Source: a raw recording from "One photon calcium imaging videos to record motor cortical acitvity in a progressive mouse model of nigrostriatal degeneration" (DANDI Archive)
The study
The authors image primary motor cortex (M1) repeatedly at several ages in MitoPark mice, which gradually lose nigrostriatal dopamine neurons, and in control mice, during a reach-to-grasp task.

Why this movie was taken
It is one of many recordings collected to compare M1 activity across ages and genotypes; nobody chose this excerpt for its content, and it may be uneventful. MitoPark mouse ncb1841, 16-week age point, freely moving; no reach times are given. Virally delivered CaMKII-GCaMP6f (brighter as calcium rises when a neuron fires) labels excitatory neurons, listed as layer 5 intratelencephalic cells, seen from the side through a prism GRIN lens with a head-mounted one-photon microscope. Left: fluorescence, with out-of-focus glow; any blood vessels look dark. Right: same field, local dF/F minus its blur, zeroed at each pixel's 25th percentile, black -0.2% to white +3.0%; field-wide changes are removed, and vessel edges can show with motion or width changes. Recorded at 20 Hz, 7 raw frames averaged per frame (about 0.35 s); 171 frames, 0 to 59.45 s, from late in the session. No motion or bleaching correction; scale not recorded; orientation may be rotated or mirrored.

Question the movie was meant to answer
Which M1 neurons are active, when and where in the field, at this age in a MitoPark mouse?

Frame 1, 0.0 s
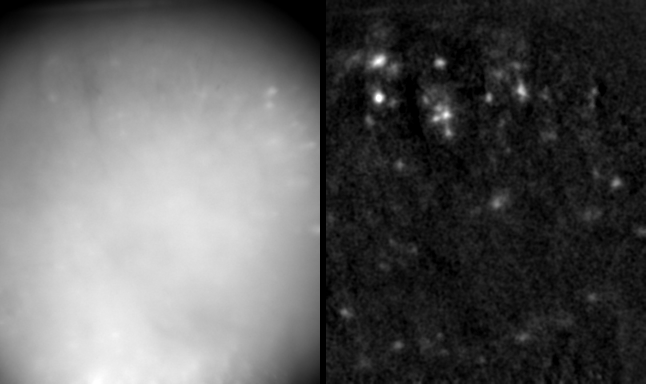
The excitatory neurons of primary motor cortex (M1) labelled here, listed as layer 5 intratelencephalic cells, exchange signals with other cortical areas and with striatum, and help shape skilled reaching. When such a cell fires, calcium enters through voltage-gated channels and GCaMP6f brightens, then fades over some hundreds of milliseconds, so each signal reports recent spiking, smoothed in time. In MitoPark mice, mitochondrial failure gradually kills dopamine neurons. Striatal dopamine release is clearly reduced by 16 weeks, and the nigrostriatal path degenerates earlier and more than the mesolimbic one (PMC6940785). In rats, most dopamine neurons that supply M1 lie in the ventral tegmental area (PMC3791680), so M1 itself may lose less than striatum. The recording asks which M1 cells still fire, when and where, though one animal without a control cannot isolate the effect of dopamine.

The network is already sparsely active. Two compact sources, probably somata, are strongly active on one side of a dark streak that is probably a vessel, while a cluster of small sources is active on its other side; these could be neighbouring cells or the soma and dendrites of fewer cells. Weaker sources are scattered elsewhere, and most of the field is near its baseline. The raw fluorescence is mostly diffuse glow from out-of-focus tissue, so silent cells cannot be counted, and one frame cannot show whether these signals are rising or decaying.

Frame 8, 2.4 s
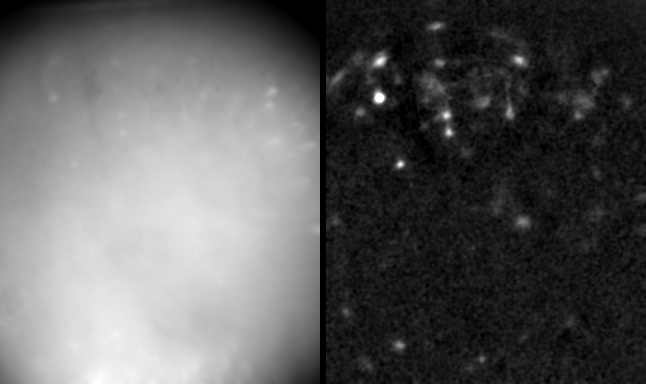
Different neurons are taking turns rather than the whole population firing together. Of the two strong sources beside the probable vessel, one nearly doubles to about 13% above baseline by 1.8 s and both then begin to decline while still bright. A rise lasting well over a second means calcium is being added faster than it is cleared, so these cells are probably spiking repeatedly.

Across the vessel, the cluster comes apart in time: one side source fades after 0.7 s, the brightest persists, and the one below it strengthens from 2.1 s. That favours several cells with separate spike trains over a single cell. A small source nearby peaks around 1.8 s and begins to dim by 2.4 s.

From 2.1 s another neuron becomes active with a thin straight process attached, probably a pyramidal soma and its apical dendrite, filled by calcium as spikes travel back into it. Weaker, blurred sources also appear farther across, perhaps out-of-focus cells. Faint edge patterns at 0.3 s look like brief tissue motion, so small changes then are unreliable.

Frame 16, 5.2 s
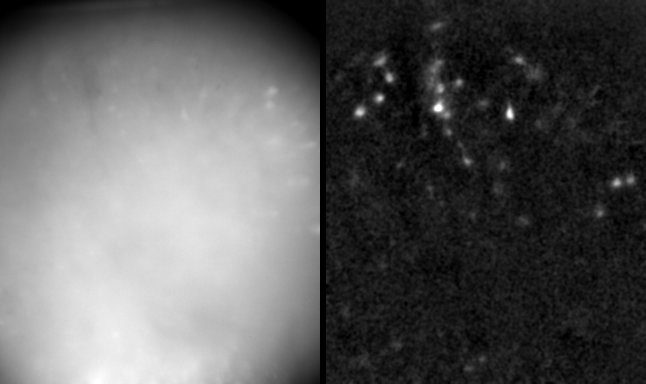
Activity passes to a partly new set of neurons. Both strong sources beside the probable vessel weaken gradually, each taking over 2 s to fall to half, more slowly than GCaMP6f usually decays after a short burst, so their firing is probably tapering rather than stopping abruptly. Two neighbours brighten by 4.9 s as they fade. Across the vessel, the earlier pair dims while a new source just beside it appears by 4.9 s and is strongest at 5.2 s, supporting several cells with separate spike trains.

The neuron with the process does not change evenly along its length. Its process is brightest around 3.5 s, its soma around 4.2 s; by 5.2 s the process has fallen to about a fifth of its own peak while the soma keeps about two thirds. In layer 5 cells of visual cortex, calcium also rises and decays more slowly in the soma than in the dendrites (PMC6974354), so faster dendritic clearance is a likely reason. A second cell shows a fainter process by 5.2 s, extending toward the same side of the field, which suggests aligned apical dendrites. Two neighbouring sources far across the field activate in sequence at 4.9 and 5.2 s.

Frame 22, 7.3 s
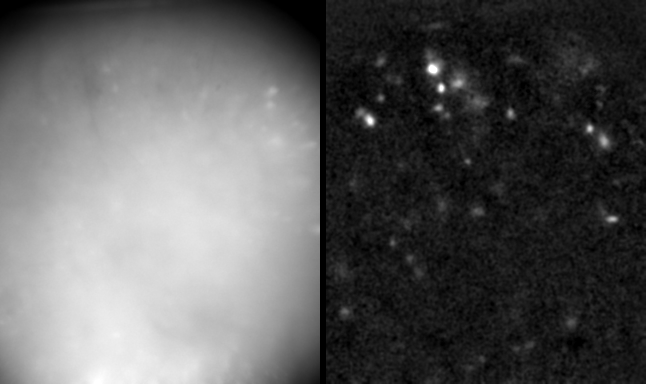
Firing is handed along a row of neighbouring neurons. The lowest peaks at 5.2 s and fades, the middle one turns on by 5.6 s and peaks at 6.3 s, and the uppermost turns on by 5.9 s and peaks at 7.0 s. By 7.3 s the uppermost is still strong while the middle one has lost nearly half its signal. Steps of several tenths of a second are far too slow for a spike spreading through one cell's dendrite, so these are probably separate cells firing in overlapping bouts. One pass cannot show whether the order is a repeatable sequence.

Similar turnover occurs across the probable vessel, where several sources fade and another strengthens from 6.3 s. Far across the field, the earlier pair fades by 5.9 s; then one neuron rises from 6.3 s to a peak at 7.0 s, and as it wanes its broader neighbour, rising from 6.6 s, comes close to matching it by 7.3 s.

The teardrop-shaped neuron declines slowly, suggesting tapering firing. Paired bright and dark edges at 5.6 s indicate tissue motion, but the main brightenings outlast it.

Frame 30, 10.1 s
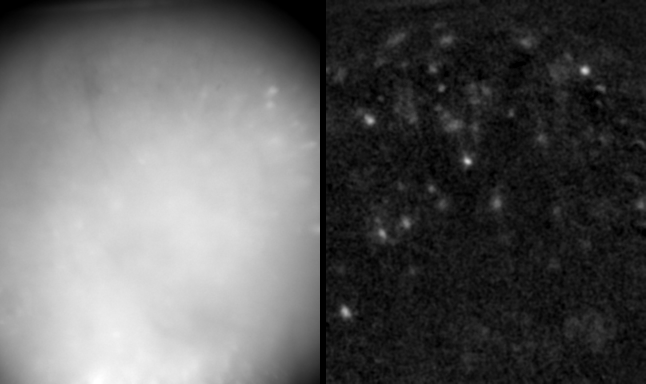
The bout along the row of neighbouring neurons ends, and firing becomes weaker and more scattered. The row shuts down in the order it switched on: the lowest cell had already halved by about 7.0 s, the middle one halves at about 8.0 s and the uppermost at about 8.4 s, and all are faint by 10.1 s. Each takes about 1.4 to 1.8 s to halve, longer than GCaMP6f's usual decay after a short burst, so spiking probably tapers. The matching order of onset and offset fits bouts of similar length started in turn. The strong cell across the probable vessel also declines, but later.

Other neurons take over. One below the row, weak at 7.7 s, is bright by 8.4 s, dips around 9.1 to 9.4 s and is bright again at 10.1 s, which could be two bouts. Another, far from the row, strengthens by about 9 s; one on the far side rises from 9.1 s to its brightest at 10.1 s, after the earlier pair there has faded.

Vessel-shaped edges from 8.4 to 9.1 s indicate tissue displacement, perhaps from the animal moving, which may distort brightness then, including the dip. The new activity outlasts it at the same sites, so displacement alone cannot explain it.

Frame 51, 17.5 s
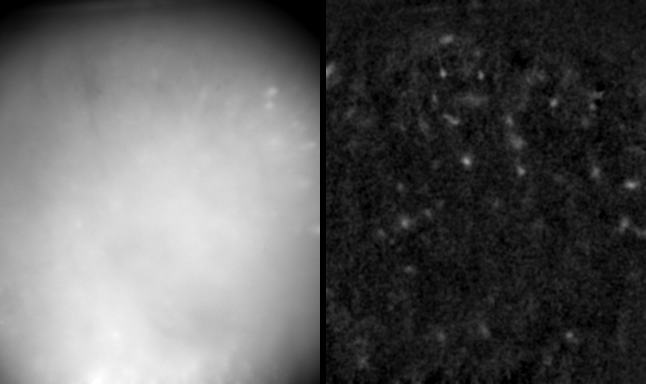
A local group of neurons is recruited together and then quietens. Around the two sources active at 10.1 s, about half a dozen close neighbours join by 11.2 s, and more by 12.6 s. Their peaks differ: a side pair leads at 11.2 s, two others dominate at 12.6 s, and another is among the strongest by 14.0 s. This argues against beads along a single dendrite and for separate cells, perhaps sharing input. The group weakens from 15.0 s and most members are faint at 17.5 s, although one is still clearly active, a gradual decline that suggests firing tapers at different times.

Elsewhere, two neurons are strongly active at 14.0 s and fade over the next 2 to 3 s, and a third, just above one of them, flares as they do so, around 14.7 s. One neuron between them and the group is bright at 10.1 s, nearly silent at 12.6 s, and bright again at 13.6 s and 16.8 s, so it fires in repeated bouts.

Vessel-like edges at 15.0 s suggest tissue motion, but the decline continues afterward. Without behaviour times, this quieter state cannot be tied to reaching or dopamine loss.

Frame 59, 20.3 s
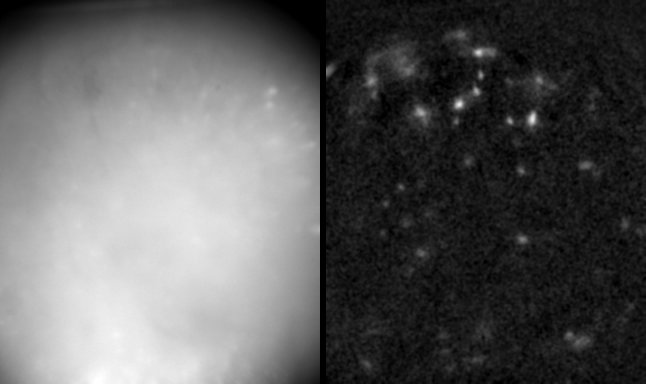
A local group of neurons switches on nearly together, ending the quiet spell. Until 19.2 s only scattered cells are active: one soma flares at 18.5 s and wanes by 19.2 s, while a neuron already bright at 17.5 s holds steady. By 19.9 s roughly ten compact sources have appeared in one part of the field, and most brighten further by 20.3 s, so calcium is still accumulating and spiking probably continues. This onset, within about 0.7 s, is tighter than the earlier staggered recruitment and suggests shared input, although calcium signals cannot show millisecond synchrony.

Several sources form a slanting chain. One was active alone earlier, which argues against a single beaded dendrite, but some could still belong to the same cell. A diffuse patch beside them builds from 18.5 s, before the compact sources, probably from out-of-focus cells or neuropil.

The steady neuron dims as the group activates, and much of the field stays quiet, so recruitment is local. No strong vessel edges accompany it, making motion an unlikely cause.

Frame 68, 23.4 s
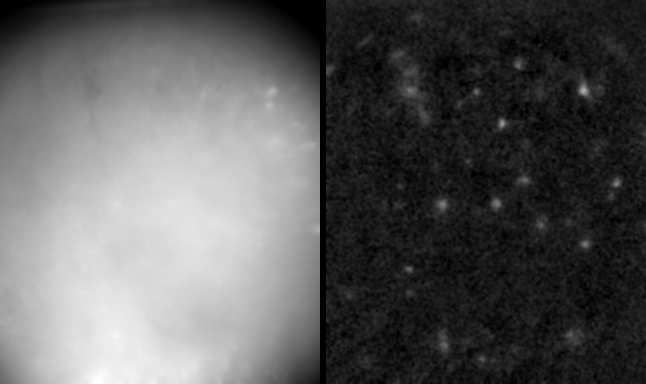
The group that switched on together also shuts off together. Most of its brightest sources lose much of their signal by 21.0 s, about as fast as GCaMP6f decays after a short burst. Spiking therefore probably stopped soon after 20.3 s, unlike the slow tapering of earlier bouts.

The chain then comes apart: one member flares at 22.0 to 22.4 s while most others keep fading, which again favours more than one cell. A faint line joins it to the source below at 23.1 and 23.4 s, however, so those two may be a soma and dendrite of one neuron.

Beside the group, a broad patch strengthens to about 21.7 s and fades by 23.1 s, probably from out-of-focus cells or neuropil. A compact neuron near it peaks around then.

Activity ends up scattered. In the formerly quiet middle of the field, one neuron builds slowly from about 21.3 s, and its neighbour rises faster from 22.4 s to a peak at 22.8 s; two more are bright at 23.4 s nearer the old group. Staggered onsets suggest less shared drive than the preceding burst.

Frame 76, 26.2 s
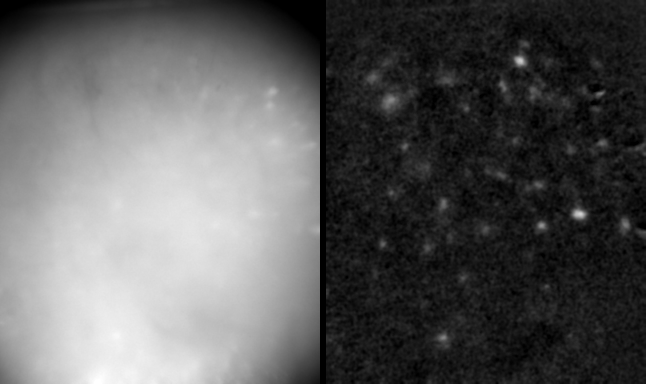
Firing dips and then resumes in a partly different set of neurons. The two cells in the middle of the field stay bright to about 24.1 s and weaken by 25.2 s. One neuron on the far side is active almost alone, appearing by 24.8 s, peaking at 25.2 s and waning by 25.9 s, consistent with a brief burst.

Several sites then reactivate. A soma active at 23.8 s, joined to a fainter neighbour by a thin line (perhaps a process), fades by 25.2 s and returns by 26.2 s. A source at or very close to that neighbour, however, is now the stronger of the two and one of the two brightest in the field, so dominance has switched within the pair. The other, near the old burst group, also fades and returns. These are probably mostly the same cells firing in repeated bouts, while blurred patches on the far side suggest new out-of-focus activity.

Strong vessel-like edges at 24.5 s show tissue motion, and paired bright and dark edges beside persistently bright spots remain at 26.2 s, so part of the dip could reflect displacement. The compact late brightenings are better explained by firing.

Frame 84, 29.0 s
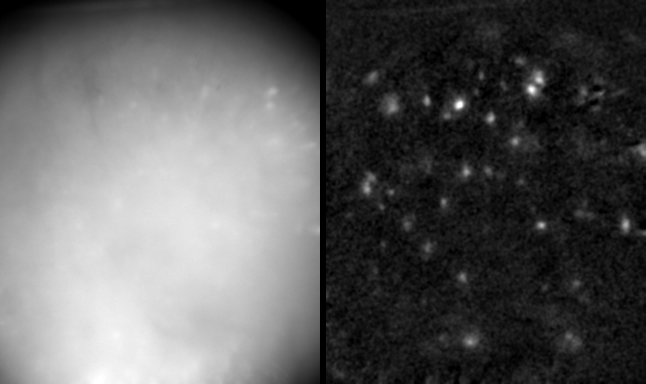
Firing passes between close neighbours, then spreads to more of the population. The two strongest neurons at 26.2 s peak around 26.6 to 26.9 s and then decline: one loses half its signal within about a second, suggesting its spiking stopped or fell sharply, while the other fades somewhat more slowly. Beside each, neighbours take over. The first cell's neighbour peaks around 27.3 to 28.0 s, and near the other, one source peaks at 27.3 s while a second builds from 26.6 s and stays bright. A companion to that second source sharpens out of diffuse glow by 28.7 s, probably another cell, though two parts of one cell remain possible.

By 28.7 s a previously quiet neuron has switched on and it brightens further by 29.0 s, as several scattered cells also join. This recruitment is broader and looser than the burst at 20 s, suggesting weaker shared drive. A broad source far across the field holds fairly steady, probably one or more out-of-focus cells. Residual displacement edges stay mainly around the bright spots at one margin, so motion does not explain these compact onsets.

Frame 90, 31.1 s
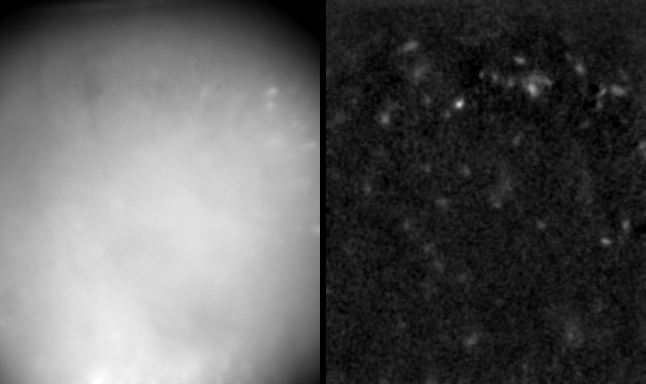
The broad recruitment ends, and activity contracts to a few cells along one side of the field. Most of the scattered neurons active at 29.0 s dim over the next 1 to 2 s. That is close to GCaMP6f decay, perhaps with some residual firing, so spiking in many of them probably stopped or fell sharply around 29.4 s. The neuron that switched on last stays brightest and declines only after about 30 s, suggesting its firing outlasted the others'.

In the middle of the field, two broader sources join two compact ones to form a loose row by 29.7 s, then all fade, a brief late recruitment. The lower cell of the bright pair persists while its companion dissolves into a diffuse patch, probably out-of-focus cells or neuropil. Small sources appear beside it by 31.1 s; these could be cells or dendrites.

One neuron near the far side turns on by 30.4 s. Faint vessel-like edges at 29.4 to 29.7 s and 30.8 s indicate slight motion, but the bright neuron stays compact, so defocus is unlikely to explain the general dimming.

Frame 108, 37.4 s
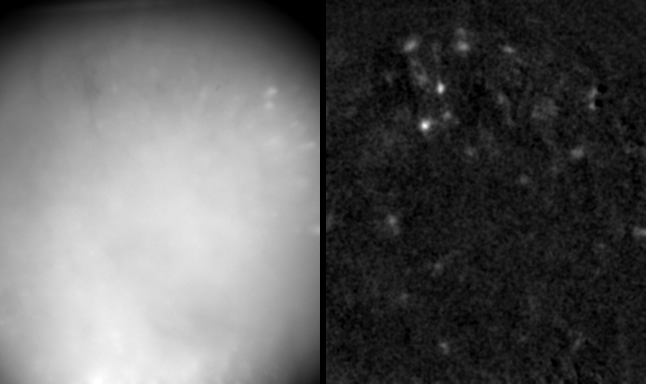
Firing spreads again, then concentrates in a local group of neurons. A mid-field cell is bright at 32.2 to 32.5 s and loses about half its signal within a second, consistent with a short burst. A thin streak remains there until 35.3 s, probably a dendrite, though perhaps another cell's, since dendrites often clear calcium faster than somata. Two other neurons, one above the other, also flare briefly, the lower peaking at 33.9 s and the upper at 36.0 s.

Other activity lasts longer. A horizontal band of sources stays active to 34.3 s, weakens by 35.3 s and is nearly gone by 36.4 s. Three cells toward the far side become clear by 34.3 s, and two have largely faded by 36.4 s.

Near the old band, diffuse patches at 34.3 s, probably out-of-focus cells or neuropil, precede compact sources at 36.4 s. One of these strengthens by 37.4 s while two neighbours dim, and another neuron brightens nearby, favouring separate spike trains. Paired edges at 37.4 s indicate tissue motion, but they lie mainly at the margins.

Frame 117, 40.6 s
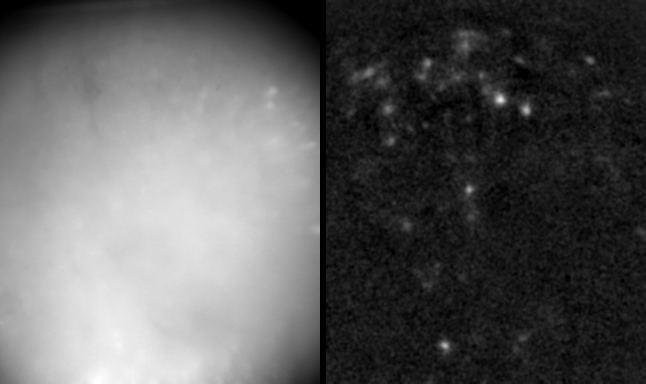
A local group of neurons is recruited nearly together, then its activity narrows to a few cells. The two sources that dominate at 37.4 s are still active at 37.8 s, but by 38.5 s about ten compact sources around them are lit and the brighter of the two has faded, so the active set has both grown and changed. Strong vessel-like edges at 37.8 s show tissue motion just beforehand; they have largely gone by 38.5 s while the sources persist, which favours firing. The animal may have moved, but no behaviour times test that.

Most members then dim over 1 to 2 s. One strengthens by 39.2 s and stays bright to 40.6 s, probably through continued spiking, and its neighbour joins from 39.5 s. A faint band along the slanting row at 39.5 to 39.9 s could be a dendrite or blurred cells.

By 40.6 s firing has spread beyond the group: a mid-field neuron appears just above an older diffuse patch, and a distant cell weakly active at 37.4 s fires again, more strongly.

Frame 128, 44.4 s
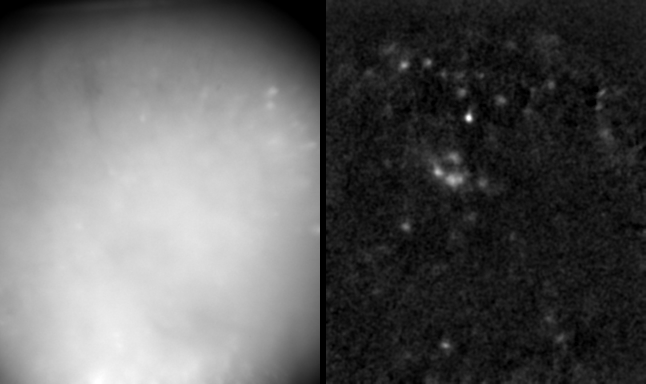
Firing passes from the earlier local group to one strongly active neuron, then to a new cluster. The group's dominant cell stays bright to 42.0 s and fades over the next 2 s, suggesting tapering firing, while its neighbour dims sooner. A teardrop-shaped neuron appears at 42.0 s and peaks at 42.7 to 43.0 s, visible even in raw fluorescence. A short process lights with it, probably the base of its apical dendrite. The process is back near background by about 43.8 s, when the soma still keeps about 60% of its peak, the same order as in the earlier teardrop-shaped cell, although this neuron lies several cell widths away and is a different one. Vessel-like edges mark motion at 42.0 s, but this neuron strengthens after they fade.

In mid-field, the upper cell fades as the older diffuse patch below sharpens into a compact source, so that patch probably included a separate neuron. By 43.7 s a diffuse patch appears between this pair and the teardrop, resolving by 44.4 s into several compact sources, probably neighbouring cells recruited within about a second.

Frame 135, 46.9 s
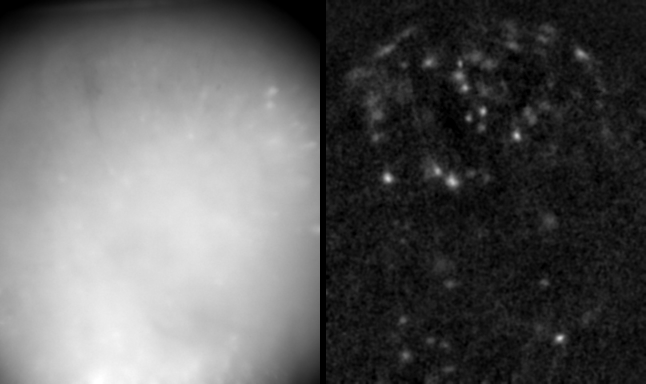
Firing spreads through the population in steps, while the newest cluster narrows to two persistent neurons. Its upper members fade by about 45.1 s, and the remaining neighbours exchange dominance: the lower leads at 45.1 s, the upper at 46.2 s and the lower again by 46.5 s. This favours separate cells, each probably still spiking rather than just clearing calcium.

The teardrop-shaped neuron wanes gradually as one neighbour brightens by 45.1 s and another from 46.2 s, leaving a small trio with different time courses. A close pair beyond them peaks around 45.1 s and then fades, while a neuron below that pair strengthens from 46.2 s. A previously quiet cell beside the persistent two builds over the same period, and a far-side neuron flares by 46.2 s. These staggered onsets suggest loosely shared drive.

Elongated bands along the field's margin persist to 46.9 s; they could be dendrites, but tissue displacement is also plausible. The compact sources deeper in the field are better explained by firing.

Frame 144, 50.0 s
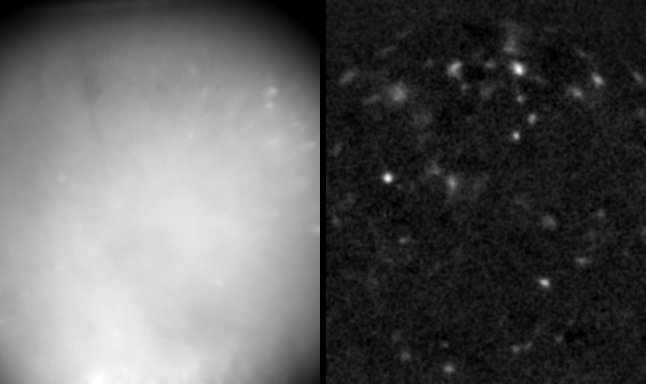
Firing concentrates in a few strongly active, well-separated neurons, then thins across much of the population. By 47.6 s the small trio has dimmed, while a neuron just above the one that strengthened from 46.2 s becomes intense. A faint line and a small source extend from it toward the field margin at 47.6 and 47.9 s, probably its apical dendrite, though the source could be another cell. By 48.6 s the line has fallen to about a third of its peak while the soma keeps about 80%, as in earlier cells; soma and neighbour then wane together.

The cell beside the persistent two stays bright to 50.0 s, suggesting sustained spiking. The two dip by 48.3 s and partly recover at 49.0 s, consistent with renewed firing. Farther across, one neuron and its neighbour rise by 47.9 s, but the neighbour fades sooner, favouring separate spike trains.

Near the opposite margin, several sources fade by 49.7 s as one neuron builds to its brightest at 50.0 s. Slight tissue motion around 49.0 s stays mainly at the margin.

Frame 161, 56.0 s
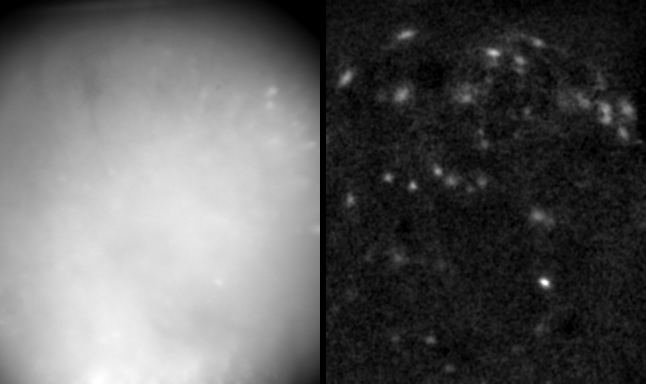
Firing moves from a few dominant neurons to neighbouring groups, and one distant cell fires a second bout. Of two strong neurons near the margin, one peaks at 51.1 s and both dim by 52.1 s, as a smaller source close by brightens. In mid-field, a neuron flares at 53.2 s; by 53.9 s several sources beside it are active in a row, just as it weakens. The row dims at 54.9 s and partly recovers by 56.0 s while the first cell stays faint. These different time courses favour separate, loosely co-driven cells over one beaded dendrite.

The distant cell, bright at 50.0 s and faint by 52.1 s, returns intensely by 54.9 s and stays bright at 56.0 s, visible even in raw fluorescence, so it is probably still spiking. Near one side margin, diffuse patches from 53.2 s, probably out-of-focus cells or neuropil, give way to a compact cluster by 56.0 s. Elongated sources and dark spots near the upper margin could reflect displacement, so activity there is less certain.

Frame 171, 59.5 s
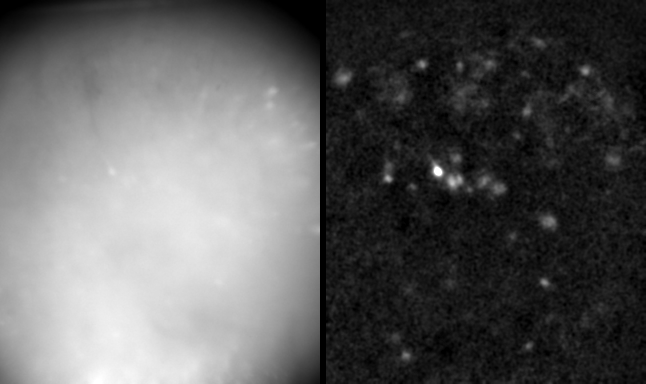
Firing contracts onto a mid-field neuron and its neighbours as other groups shut down. One member of the earlier row, the upper of the two cells that exchanged dominance around 46 s, strengthens from 56.3 s, becomes intense by 57.7 s and is still climbing at 59.5 s, visible even in raw fluorescence, so it is probably still spiking. A thin process, probably its apical dendrite, is clearest at 58.4 s and still faintly visible at the end.

Two sources to one side of it peak at 57.0 to 57.4 s and then fade. The row on its other side is nearly silent at 57.7 s, then about five sources return by 58.4 s, with the nearest strengthening further. Their renewed activity suggests recurring, loosely shared input to neighbouring cells.

Elsewhere, a broad two-lobed source flares at 56.3 to 56.7 s and fades; only one lobe is prominent at 59.5 s, favouring two cells. The side cluster dims by 57.7 s as a patch beside it sharpens, then fades too. The distant cell declines but remains active. The excerpt thus ends with local, shifting bouts continuing; without controls or behaviour times, these cannot be attributed to dopamine loss or reaching.

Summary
Excitatory M1 neurons work in shifting combinations: spiking admits calcium, GCaMP6f brightens, and each signal fades once firing stops. Of about 215 sites that become active in the minute, typically 14 are active at once (range 3 to 24). At 0 s two strong sources and a nearby cluster fire, and between 5.2 and 7.0 s activity passes along a row of neighbours that then shut down in the same order. From 10.1 to 14.0 s a local group joins step by step, then tapers until most members are faint by 17.5 s. At 19.9 to 20.3 s about ten sources switch on nearly together, and most lose much of their signal by about 21 s. Looser recruitment follows near 29 s, and another local burst near 38.5 s. A teardrop-shaped neuron dominates at about 43 s, a mid-field cluster appears at 44.4 s, and a few separated neurons lead at about 47.6 s. By 59.5 s one mid-field neuron and its neighbours dominate. Close neighbours often rise and fall separately, which suggests separate spike trains. Shared input is plausible for the tightest burst, at 20 s, but the number of sites active together across the field never exceeds what independently shifted traces give.

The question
The movie answers this partly. It shows when and where compact sources, mostly probable somata, become active: early near the probable vessel (0 s), in local groups (12.6, 20.3, 38.5 and 44.4 s), scattered more widely (29.0 s), and in mid-field at the end (59.5 s). About 70% of the active sites lie in the half of the field toward one margin, and few lie near the opposite one.

It does not give a complete list of active cells. Glow hides silent and out-of-focus neurons, the percentile baseline can hide steady firing, and motion makes margin signals doubtful. Cell type cannot be checked here. Without reach times, behaviour cannot be assigned as a cause. Single clips from two control mice, treated the same way, show typically 10 of about 130 and 2 of about 70 sites active at once, and one from this mouse at 14 weeks shows 9 of about 170. They vary too much to reveal an effect of dopamine loss.

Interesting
1. The mid-field cluster of 44.4 s fires again at 53.9 to 56.0 s and at 59.5 s, at the same positions, and the cell that led at 45.8 s leads again at 59.5 s. Its cells may form a local ensemble with shared input. Confidence is high for reuse, low for a true ensemble: within this minute, about one in nine sets of time-shifted traces clustered as strongly. Test: motion-correct, extract single-cell traces, and repeat the comparison across the whole session.

2. Thin processes light with several somata and fade first. In one cell the process peaks about 0.7 s before the soma and is down to about a fifth of its peak at 5.2 s, when the soma keeps two thirds; a second cell shows the same order at 43 to 44 s. The difference holds after scaling each to its own peak, so weak process signal alone does not explain it. Back-propagating spikes probably load apical dendrites, which clear calcium faster, as in visual cortex layer 5 (PMC6974354). Confidence is good for the order, moderate for the cause. Test: two-photon imaging of soma and dendrite together.

3. Two adjacent spots near one margin stay bright in raw fluorescence, varying by under 2% through the minute. At the matching place in this mouse's 14-week clip there are two weaker spots, with under half the contrast, so they may have brightened over two weeks, or focus may differ. They could be tonically active, overfilled with indicator, unhealthy or autofluorescent. Confidence is low on the cause. Test: follow them across all ages and check histology for nuclear GCaMP filling and lipofuscin.

